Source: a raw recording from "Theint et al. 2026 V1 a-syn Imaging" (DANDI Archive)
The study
Lewy body dementias involve alpha-synuclein aggregates in cortical neurons and impaired visual perception. Thy1-jRGECO1a mice were injected in primary visual cortex (V1) with alpha-synuclein pre-formed fibrils, which seed aggregates, or a control solution, and imaged awake through a cranial window over the following months.

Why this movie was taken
It is one of many recordings, not chosen for what it shows, taken 3 months after injection; the file does not say which injection this mouse got. Upper-layer V1 is imaged by two-photon microscopy at 10 Hz. jRGECO1a brightens in neurons and their processes when they fire; it does not report aggregates. Left: fluorescence. Right: dF/F in the same field against each pixel's 30th percentile, black 0%, white +89%; faint flickering grain is photon noise. By protocol, gratings in one of 8 directions were shown to the opposite eye for 1 s, with 3 s of gray between; onsets and directions are not in the file. The 150 frames, 0.4 s apart (0 to 59.6 s), each average 4 raw frames, so fast events are blurred. Frames are rigidly aligned, trimmed and smoothed; motion in depth and bleaching are uncorrected. Pixels are 1.1 µm.

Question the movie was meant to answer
How does cortical alpha-synuclein pathology affect spontaneous and visually evoked neuronal activity?

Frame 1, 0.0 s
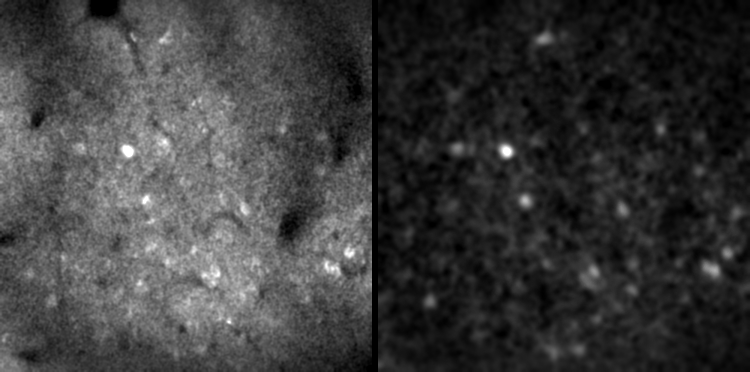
This is a sheet of upper-layer V1 in an awake mouse, where jRGECO1a-expressing neurons, mostly glutamatergic pyramidal cells in Thy1-jRGECO1a lines (PMC6181368), sit in a dense mesh of their own dendrites and axons. Blood vessels carry no indicator and cross the tissue as dark gaps and a thin branch. When a neuron fires, calcium enters through voltage-gated channels and the indicator brightens, then falls by half within about 0.1 to 0.2 s of the last response in these lines (PMC6181368), so a cell that stays bright for a second is probably still spiking. In healthy V1, firing is sparse, many cells prefer particular grating orientations or directions, and running and arousal alter their gain. Alpha-synuclein is normally a presynaptic protein; fibril seeds recruit it into aggregates that could disturb transmitter release or excitability. The recording asks whether firing at rest or to gratings is altered, but aggregates are not visible here and the injection is unknown.

At this moment only a few cells are active. One compact, probably somatic source is strongly elevated above its baseline, and roughly ten to twenty others are weakly raised, including a cluster of cell bodies near the large vessel. The neuropil between them is also slightly raised, by about a tenth. One frame cannot separate new firing from decaying calcium, nor spontaneous from evoked activity.

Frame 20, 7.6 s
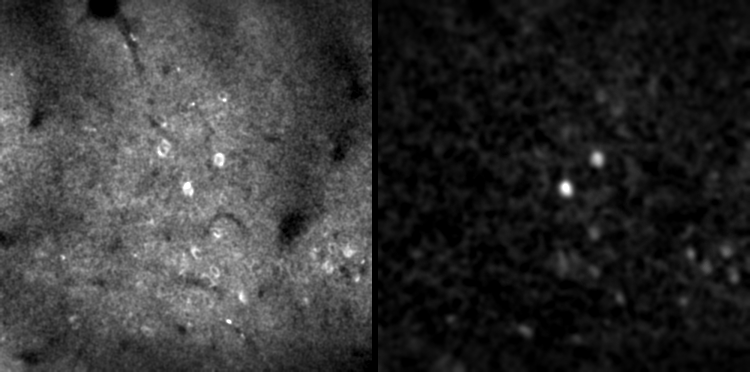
Activity passes from one small set of neurons to another, and the shared neuropil brightens briefly twice. The neuron that was brightest at the start stays strong at 1.2 s, dims by 2.4 s and has faded by 4.0 s, as expected when firing stops and calcium is cleared. Beside the large vessel, two neighbouring cells are strongly active together at 1.2 s, then separate: one remains high at 2.4 s while the other falls, and the second rises again by 3.6 to 4.0 s. That rebound implies fresh spikes, so these neighbours are not locked together. After a quieter spell at 5.2 to 6.4 s, a central neuron becomes very bright by 6.8 s and a second joins at 7.2 s; one shows a ring, consistent with a cell body whose nucleus excludes the indicator.

The neuropil peaks at 2.8 s and again at 6.8 to 7.2 s, about a tenth above baseline, while the vessels stay sharp. The 4 s spacing is what successive gratings would give, though two peaks do not prove it. Depth motion is an unlikely cause of the strong, isolated somatic rises.

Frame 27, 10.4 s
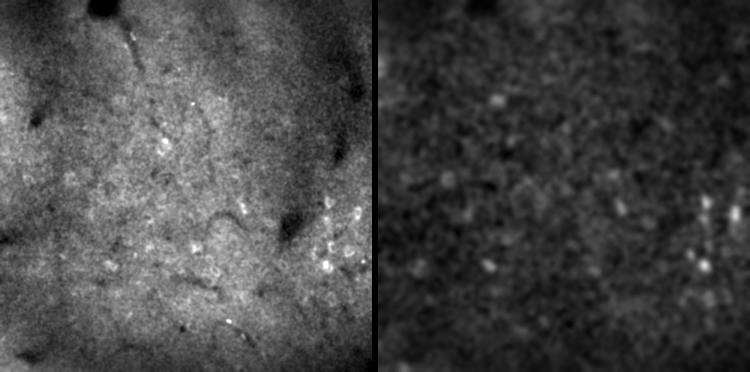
Firing passes from the central pair to neurons beside the large vessel, and the wider neuropil then brightens. The two central cells overlap with different courses: the lower is very bright from 6.8 to 7.6 s and drops at 8.0 s; the upper joins at 7.2 s, dips slightly, is very bright again at 8.0 s and falls by 8.4 s. A shared input with different delays or separate inputs are both possible.

Near the vessel, one neuron is strongly active at 8.0 to 8.4 s, dims through 9.2 s and is bright again at 9.6 to 10.0 s, which means renewed spiking. By 10.4 s it has faded, while a neighbour that joined at 10.0 s and cells higher in the group are bright.

At 10.4 s the previously dark neuropil rises across the field by about 15%, from baseline one frame earlier. Summed dendritic and axonal activity is the simplest cause, because vessels and resting somata keep their sharpness. The neuropil last peaked at 6.8 to 7.2 s, so the spacing is again close to the 4 s stimulus cycle.

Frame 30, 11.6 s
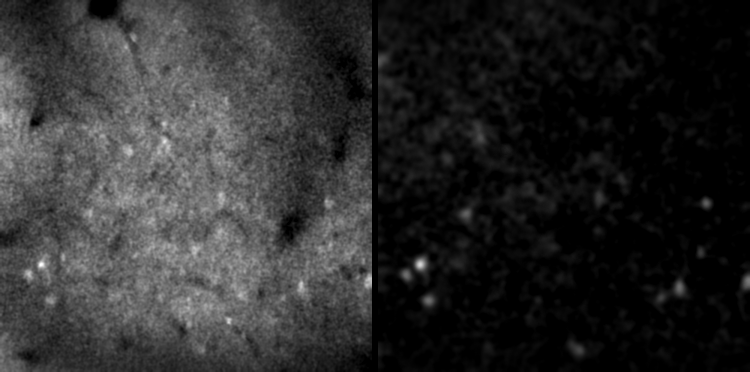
The neuropil's broad rise is brief and falls to near baseline by 11.6 s, while firing shifts to other neurons. Most of the vessel-side cells fade by 10.8 s, but the upper one stays bright until 11.2 s before dimming, so they do not switch off together. Across the field, one neuron lights up abruptly by 10.8 s with a weaker neighbour that peaks at 11.2 s. Both are still raised at 11.6 s, when a third joins; with this fast indicator, that persistence probably means continued spiking. A central cell peaks at 10.8 s and dims by 11.2 s, and other sources appear below the vessel group.

This could be a grating response handing over to differently tuned cells, or spontaneous turnover. The curved vessel and several ring-shaped somata lose definition by 11.6 s, so the imaged depth has shifted by then. But the neuropil rose at 10.4 s and was already subsiding at 10.8 and 11.2 s while they were still sharp, so motion does not explain its rise; it only makes the weaker sources at 11.6 s doubtful.

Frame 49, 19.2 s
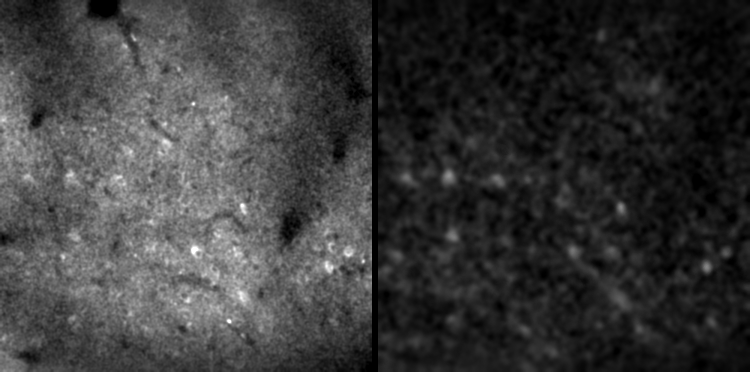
The network falls nearly silent, then recruits scattered neurons in two episodes. The trio active at 11.6 s is down to one clear member by 12.8 s and quiet by 14.0 s, as expected when spiking stops and calcium is cleared; a resting-bright central neuron was raised briefly at 12.0 s. About ten separate cells are up by 14.8 to 15.2 s and most have faded by 16.8 s. A cell below the centre, strong at 14.8 s, is low at 16.8 s, bursts harder at 17.2 s and is weakly raised again at 19.2 s, so some members are reused. As that second burst fades, the resting-bright neuron becomes the brightest at 18.0 s, with a partly different set around it, and is back near baseline by 19.2 s. Successive gratings driving overlapping tuned sets could do this, but so could spontaneous activity.

The neuropil rises weakly near 14.8 s and by almost a tenth at 19.2 s, when a row of cells and an oblique streak, perhaps a dendrite, are also up. Definition dips at 18.8 s but has returned by 19.2 s, so the second rise is not simply blur.

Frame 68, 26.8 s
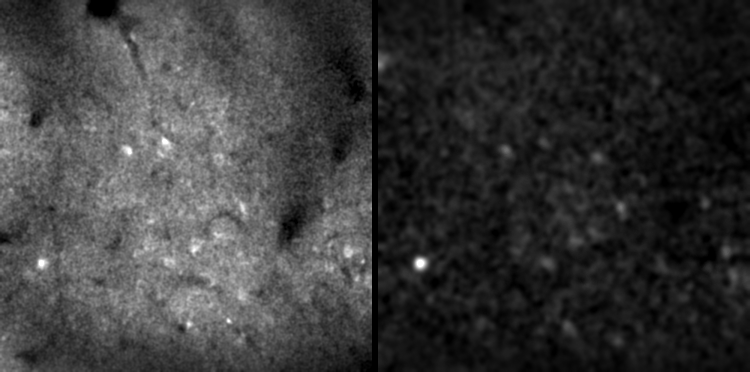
Firing keeps moving between small sets of neurons, falls nearly silent at 25.6 s, then restarts. At 20.0 to 21.6 s a neuron far from the large vessel and a ring-shaped soma beside it each fire twice, partly out of step: both are up at 20.4 s, only the vessel-side cell at 21.2 s, mainly the far one at 21.6 s. An elongated soma, or two touching cells, rises at 21.6 s, fades and is high again at 24.4 s.

The strongest event comes at 22.8 to 23.2 s, when a central neuron and a cell near the far edge become very bright and the neuropil rises by about a tenth. The vessels are sharp at 22.8 s and blur strongly only from 23.2 to 24.8 s, so firing began before the depth shift. That central neuron is the lower member of the pair at 6.8 s, returning 16 s later.

At 26.4 s several cells rise, including a resting-bright central neuron that is back near baseline by 26.8 s. The dominant cell at 26.8 s is the one that lit up at 10.8 s, again 16 s later. Four stimulus cycles would bring back the same grating if directions follow a fixed order, a guess that would explain both returns.

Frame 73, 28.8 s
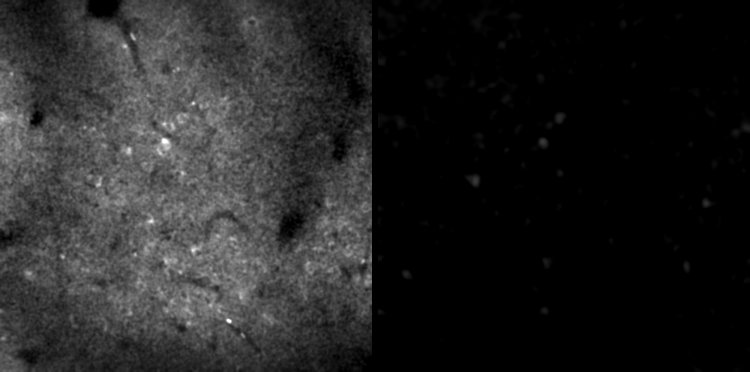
Firing spreads from the single dominant neuron to a few others, then subsides within about two seconds. That neuron is still very bright at 27.2 s as a close neighbour joins. It then dims at 27.6 s and is almost gone by 28.0 s, while the neighbour lasts longer, so the two overlap without switching off together. One of the resting-bright central cells fires: it rises at 27.2 s, peaks at 28.0 s and fades by 28.8 s to a ring-shaped soma, consistent with the end of a burst. Another cell briefly joins it at 28.0 s. The dominant cell and its neighbour also followed one another at 10.8 to 11.2 s, 16 s earlier, which favours a repeated stimulus over chance.

By 28.8 s only faint somatic signals remain and the neuropil has fallen from about a tenth above baseline to slightly below it. The vessels change little from 27.2 to 28.8 s, so reduced input to the local network explains this better than depth motion, as if a brief visual drive had ended.

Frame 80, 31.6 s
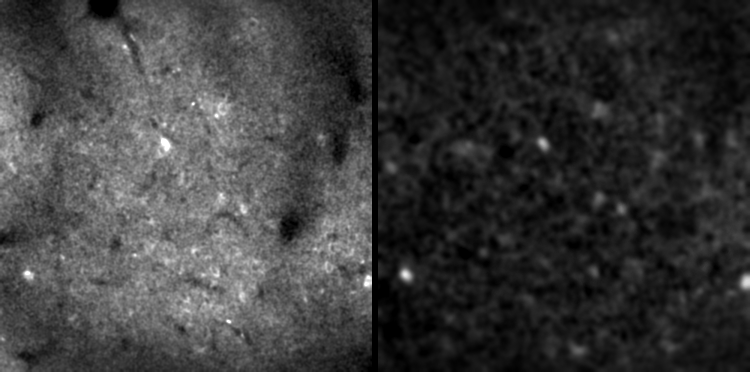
The network breaks its near-silence with a rapid recruitment, and activity then shrinks to a few persistent or newly active neurons. At 29.2 s almost nothing is raised. By 29.6 s several separate cells light up, some as clear ring-shaped somata, and the neuropil between them rises first in one half of the field before a weak rise covers all of it by 30.4 s and peaks at 31.6 s, roughly 4 s after the previous peak. The vessels stay well defined throughout, so synchronous input, probably from a grating though arousal could contribute, is more plausible than a depth shift.

Most of those cells have faded by 30.4 s, but one at the field's edge stays bright to 31.6 s, probably through repeated spiking. Two others beside the curved vessel appear at 30.8 s; one dims by 31.2 s while its partner lasts longer. At 31.6 s a far cell, active earlier, is bright again and one central cell rises; both stand clearly above the raised neuropil.

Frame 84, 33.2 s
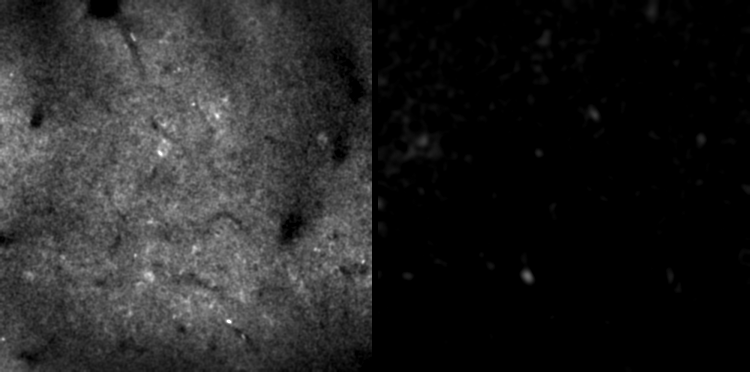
The network winds down again, and its last active neurons switch off one by one. The far cell and the central cell that rose at 31.6 s are still raised at 32.0 s, although the neuropil around them has already dropped, which supports firing in both. They are nearly back to baseline by 32.4 s. The edge cell dims gradually and disappears only by 33.2 s, so it probably fired a few trailing spikes.

Meanwhile a few others join briefly. An upper-central cell peaks at 32.8 s, and two small sources beside a dark vessel are raised at 32.4 s and fade. Another cell is bright only at 32.4 s, which fits a short burst, since this indicator can lose most of its signal within one frame.

By 33.2 s one newly raised cell dominates, only moderately, and the neuropil is below baseline. The vessels show no clear change of focus, so reduced shared input is the simpler explanation.

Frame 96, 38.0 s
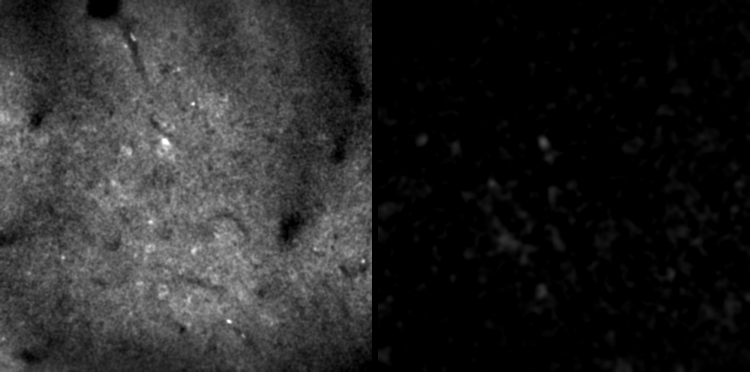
The network recruits a scattered set of neurons within two frames, then falls back to single cells. One neuron beside a small vessel becomes very bright at 33.6 s, while the neuropil is still below baseline; by 34.0 s about eight cells are up and the neuropil is climbing toward a weak field-wide peak at 34.8 s. The vessels look similar, so shared input is plausible, and the peak follows the one at 31.6 s by roughly one 4 s stimulus cycle. Most of these cells dim by 34.8 s, before the neuropil fades.

The first neuron is weak at 34.8 and 35.6 s, then very bright again at 36.4 to 36.8 s while the neuropil is below baseline. This second burst needs no broad input and falls between the expected gratings, so it is probably spontaneous. Its neighbour peaks instead at 34.8 to 35.2 s, so again adjacent cells diverge.

At 37.2 s a central neuron peaks, with a faint streak below that could be its dendrite. By 38.0 s it is fading and only weak patches remain, with the vessels still defined.

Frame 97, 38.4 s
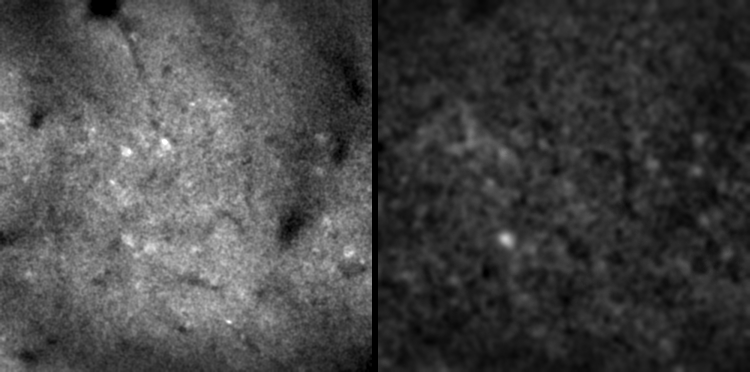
The neuropil surges and one neuron fires strongly, while the sources that stood out at 38.0 s disappear into their surroundings. A diffuse weak rise already lay at this neuron's position at 38.0 s. By 38.4 s it is a bright, compact soma, most simply because a burst of spikes has loaded it with calcium; it also fired at 29.6 and 35.2 s. Most neurons around it rise little more than the neuropil, so the drive is selective.

The neuropil jumps within 0.4 s from slightly below baseline to about 15% above it, almost uniformly. This falls 3.6 s after the peak at 34.8 s, in step with the roughly 4 s spacing since the start, so a grating is the likeliest trigger. The curved vessel and thin branch do lose definition, and a depth shift is under way, so motion may add to both rises.

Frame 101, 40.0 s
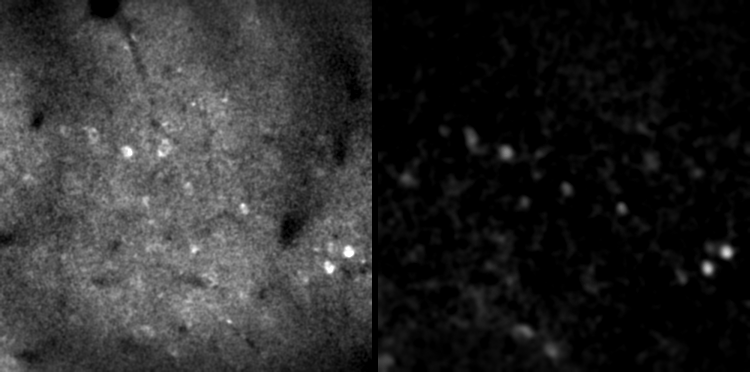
Firing moves to a central neuron and then to a synchronous pair beside a dark vessel, while the neuropil rise of 38.4 s subsides. The neuron bright at 38.4 s has gone by 38.8 s, which a short burst or the changing focus could explain. The central neuron appears by 38.8 s with a briefer partner and stays active through 39.6 s despite changing focus, then dims by 40.0 s; it is the cell that fired at 6.8 and 22.8 s, returning after another 16 s. The pair is barely raised at 39.2 s, very bright together at 39.6 s and only slightly dimmer at 40.0 s. Shared input could recruit both within 0.4 s; their onset follows the neuropil surge by about a second, so a delayed visual response or ongoing activity is possible.

The neuropil declines steadily while blur deepens to its worst at 39.2 s, so blur alone does not set its level. By 40.0 s it is near baseline, the vessels and ring-shaped somata are sharp again, and refocusing may exaggerate the weaker rises, including the resting-bright neuron.

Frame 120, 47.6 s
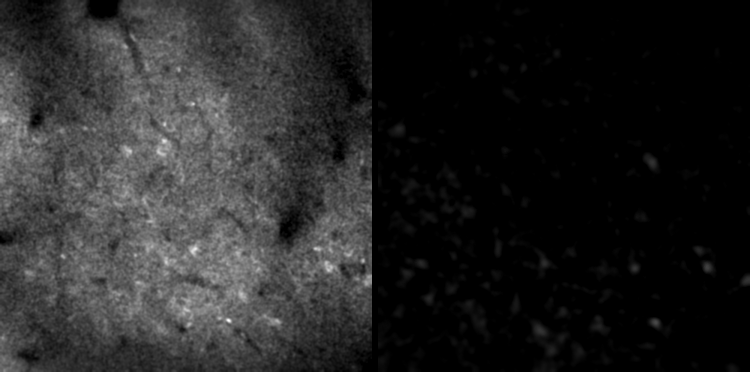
The network passes activity between single neurons, fires a short strong episode at 42.8 to 43.6 s, falls almost silent and then briefly recruits another group. As the vessel-side pair dims at 41.2 s, a neuron only weakly raised at 40.0 s becomes very bright while a ring-shaped central soma is raised. Both have largely faded by 42.4 s. One member of the pair stays raised to 42.8 s while the other reaches baseline, so even cells recruited together differ in later firing.

At 42.8 s the far cell of 10.8 and 26.8 s becomes very bright again, 16 s after its last burst, with its neighbour following at 43.6 s and a resting-bright central cell peaking at 43.2 s. The neuropil peaks at 43.2 s with the vessels defined. A grating orientation that recurs every four trials would explain this regular return.

By 44.0 to 45.2 s only a few weak somata remain and the neuropil is about a tenth below baseline. At 46.4 s one neuron becomes very bright for a single frame, with several weaker cells and a small neuropil rise that peaks at 47.2 s, again one cycle later. By 47.6 s the activity has dropped.

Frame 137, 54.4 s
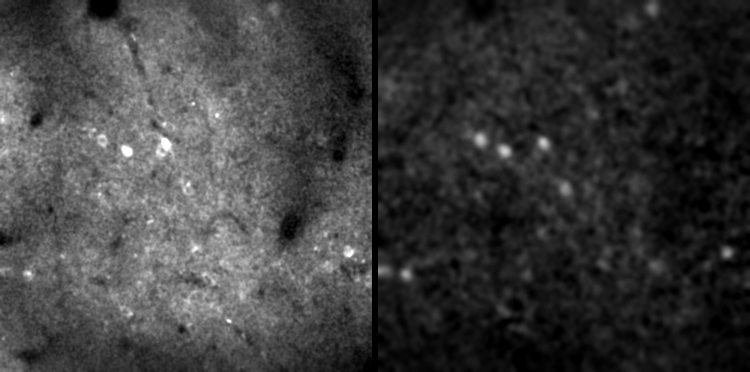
The network twice recruits a cluster of central neurons, with one vessel-side neuron firing almost continuously in between. After a dark, briefly blurred moment at 48.4 s, the vessel-side neuron and a resting-bright central neuron are strongly raised by 49.2 s, before any clear neuropil rise, and other central cells join by 50.0 s. The curved vessel is well defined, so firing explains this better than motion, and the early start suggests ongoing rather than grating-driven activity. The central cells have mostly faded by 51.2 s. The vessel-side neuron stays very bright from 49.2 to 53.6 s and dims only by 54.4 s; with such a fast indicator this means several seconds of repeated spiking. Another cell is raised at 52.0 to 53.2 s and silent by 54.4 s.

At 54.0 s the same resting-bright neuron fires again, and by 54.4 s the second resting-bright cell and an adjacent ring-shaped soma have joined it, the latter replacing the third partner from 50.0 s. The neuropil rises by about a tenth with overall focus steady, as at the earlier 4 s intervals, so a grating probably contributes to this second recruitment.

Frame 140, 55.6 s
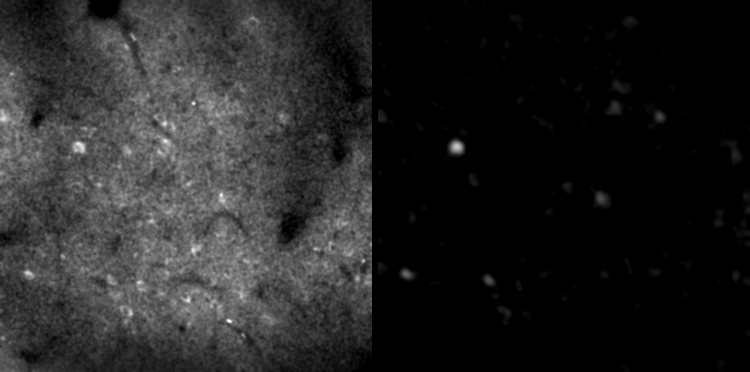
The network replaces the central group with other neurons, then quiets except for one dominant cell. The 54.4 s trio dims by 54.8 s, the pace expected once a short burst ends, while a previously quiet neuron beside it and a ring-shaped soma farther off become very bright. The lower central neuron that fired at 6.8, 22.8 and 38.8 s rises at the same moment, more weakly, for the fourth time at a 16 s interval. The new ring-shaped soma dims by 55.2 s and is barely raised by 55.6 s. The new neuron stays strong to 55.6 s even as the neuropil around it falls below baseline, so sustained or repeated spiking is likely. A distant cell raised at 54.4 s also persists, though weaker. Several differently tuned cells answering one grating would fit this turnover.

The neuropil stays about a tenth up from 54.4 to 55.2 s, then drops within 0.4 s. Focus changes little across that drop, so the end of a shared input is the likelier cause.

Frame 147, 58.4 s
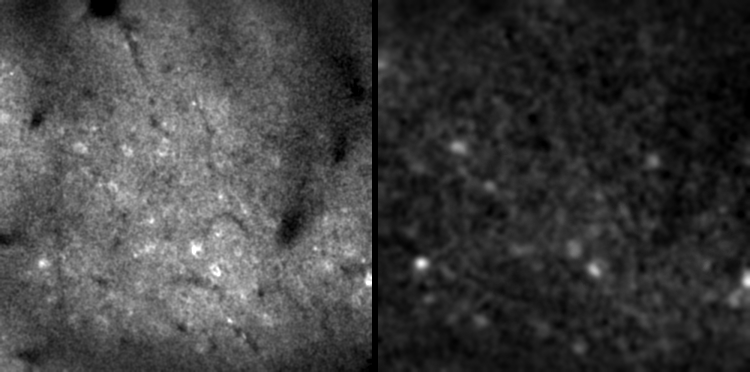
The network winds down to near-silence, then recruits scattered neurons together. The dominant neuron loses most of its signal by 56.0 s, while an elongated soma near the lower vessel becomes bright. That cell persists at 56.4 s and fades by 56.8 s, most simply a short burst. Another soma is up briefly at 57.2 s; by 57.6 s only faint somata remain and the neuropil is about a tenth below baseline.

A weak, mainly central neuropil rise appears at 58.0 s as the vessels and somata blur, so motion may contribute there. By 58.4 s the curved vessel and ring-shaped somata are clear again, yet the neuropil has climbed to about 12% above baseline across the field. The far cell, an edge cell and a central ring-shaped soma are now strongly raised, with a resting-bright neighbour weaker. The far cell is the one that fired at 10.8, 26.8 and 42.8 s, now back for a fourth time 16 s later and quiet in the stimulus cycles between, as a neuron driven by one recurring grating orientation would be. The previously dominant neuron is raised again, perhaps through fresh spikes.

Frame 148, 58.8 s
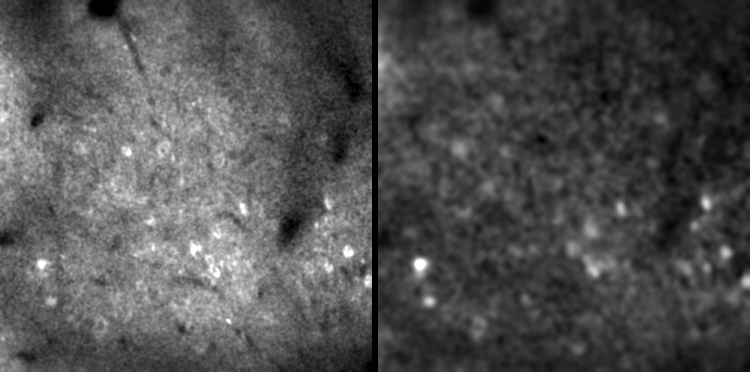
The network recruits more neurons, mainly a scattered group beside the elongated dark vessel, and the neuropil reaches its highest level of the recording. The far cell brightens further and a neighbour just below it joins, most simply continued spiking in the first and new spikes in the second. The edge cell begins to fade, while the central ring-shaped soma holds its signal. Several compact somata near the dark vessel, and one nearer the centre, become bright in both raw fluorescence and dF/F. Cells responding later or tuned differently could explain this second wave.

The neuropil is now about 20% above baseline, including at the far edge. Small details along the thin branch change, so a slight depth shift is possible, but overall structure matches the previous frame as well as at quiet times. A shared drive, probably the grating and perhaps arousal on top, is therefore the likelier cause. The far cell is the firmest case of sustained firing.

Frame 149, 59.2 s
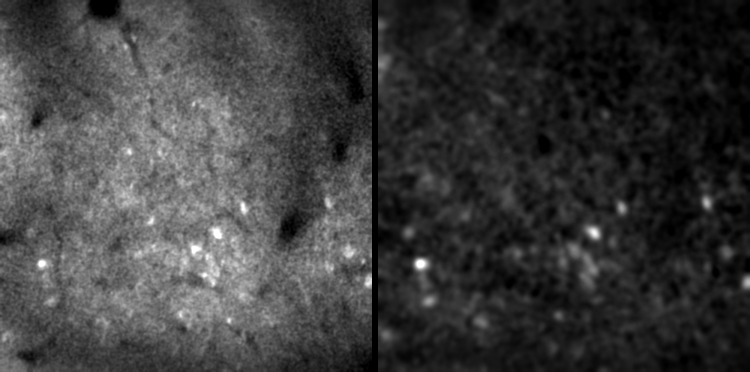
The 58.8 s recruitment narrows to a few persistent neurons, while one new central cell becomes dominant. This cell was only a diffuse, moderate rise at 58.8 s and is compact and very bright by 59.2 s, most simply because a burst has loaded its soma with calcium. The far cell stays as bright, and two neurons flanking the elongated dark vessel remain raised though dimmer, consistent with continued spiking. Meanwhile the edge cell keeps fading, the far cell's neighbour weakens, several cells beyond the dark vessel dim or disappear, and the central ring-shaped soma declines.

The neuropil falls across the field from about 20% to 10% above baseline within 0.4 s. Overall structure changes no more than usual, so withdrawal of a shared input is the simplest reading, with small focus changes perhaps adding to individual gains and losses. The neurons bright in both frames are firmer evidence of firing than the briefly raised ones.

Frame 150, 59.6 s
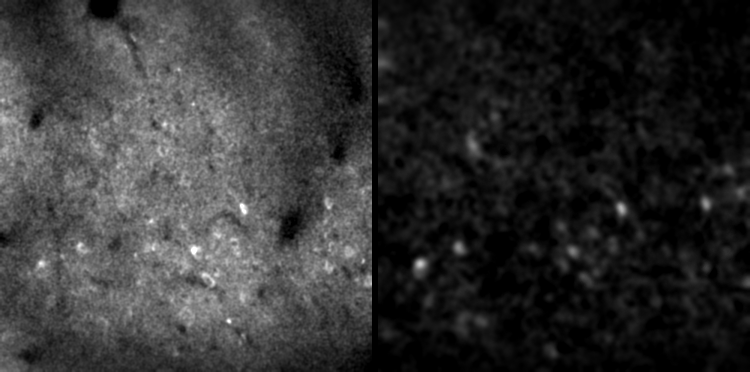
The 58.4 s recruitment winds down to a few persistent neurons. The far cell is dimmer but still among the brightest, as expected if its spiking has slowed and calcium is being cleared. The two neurons flanking the elongated dark vessel hold their signal, so continued firing is likely there, while the edge cell drops almost to baseline. A soma near the far cell becomes bright in both raw fluorescence and dF/F, perhaps through fresh spikes; it last fired at 20.0 to 21.6 s. The central cell that dominated at 59.2 s has vanished. That is fast, but this indicator loses most of its signal within one 0.4 s frame once spiking stops, so a brief burst remains the simplest explanation.

The neuropil falls to about 4% above baseline, completing a rise and fall of less than two seconds. It fits the response that has recurred every 4 s, so a grating probably drove this episode, although the stimulus times themselves are not recorded here.

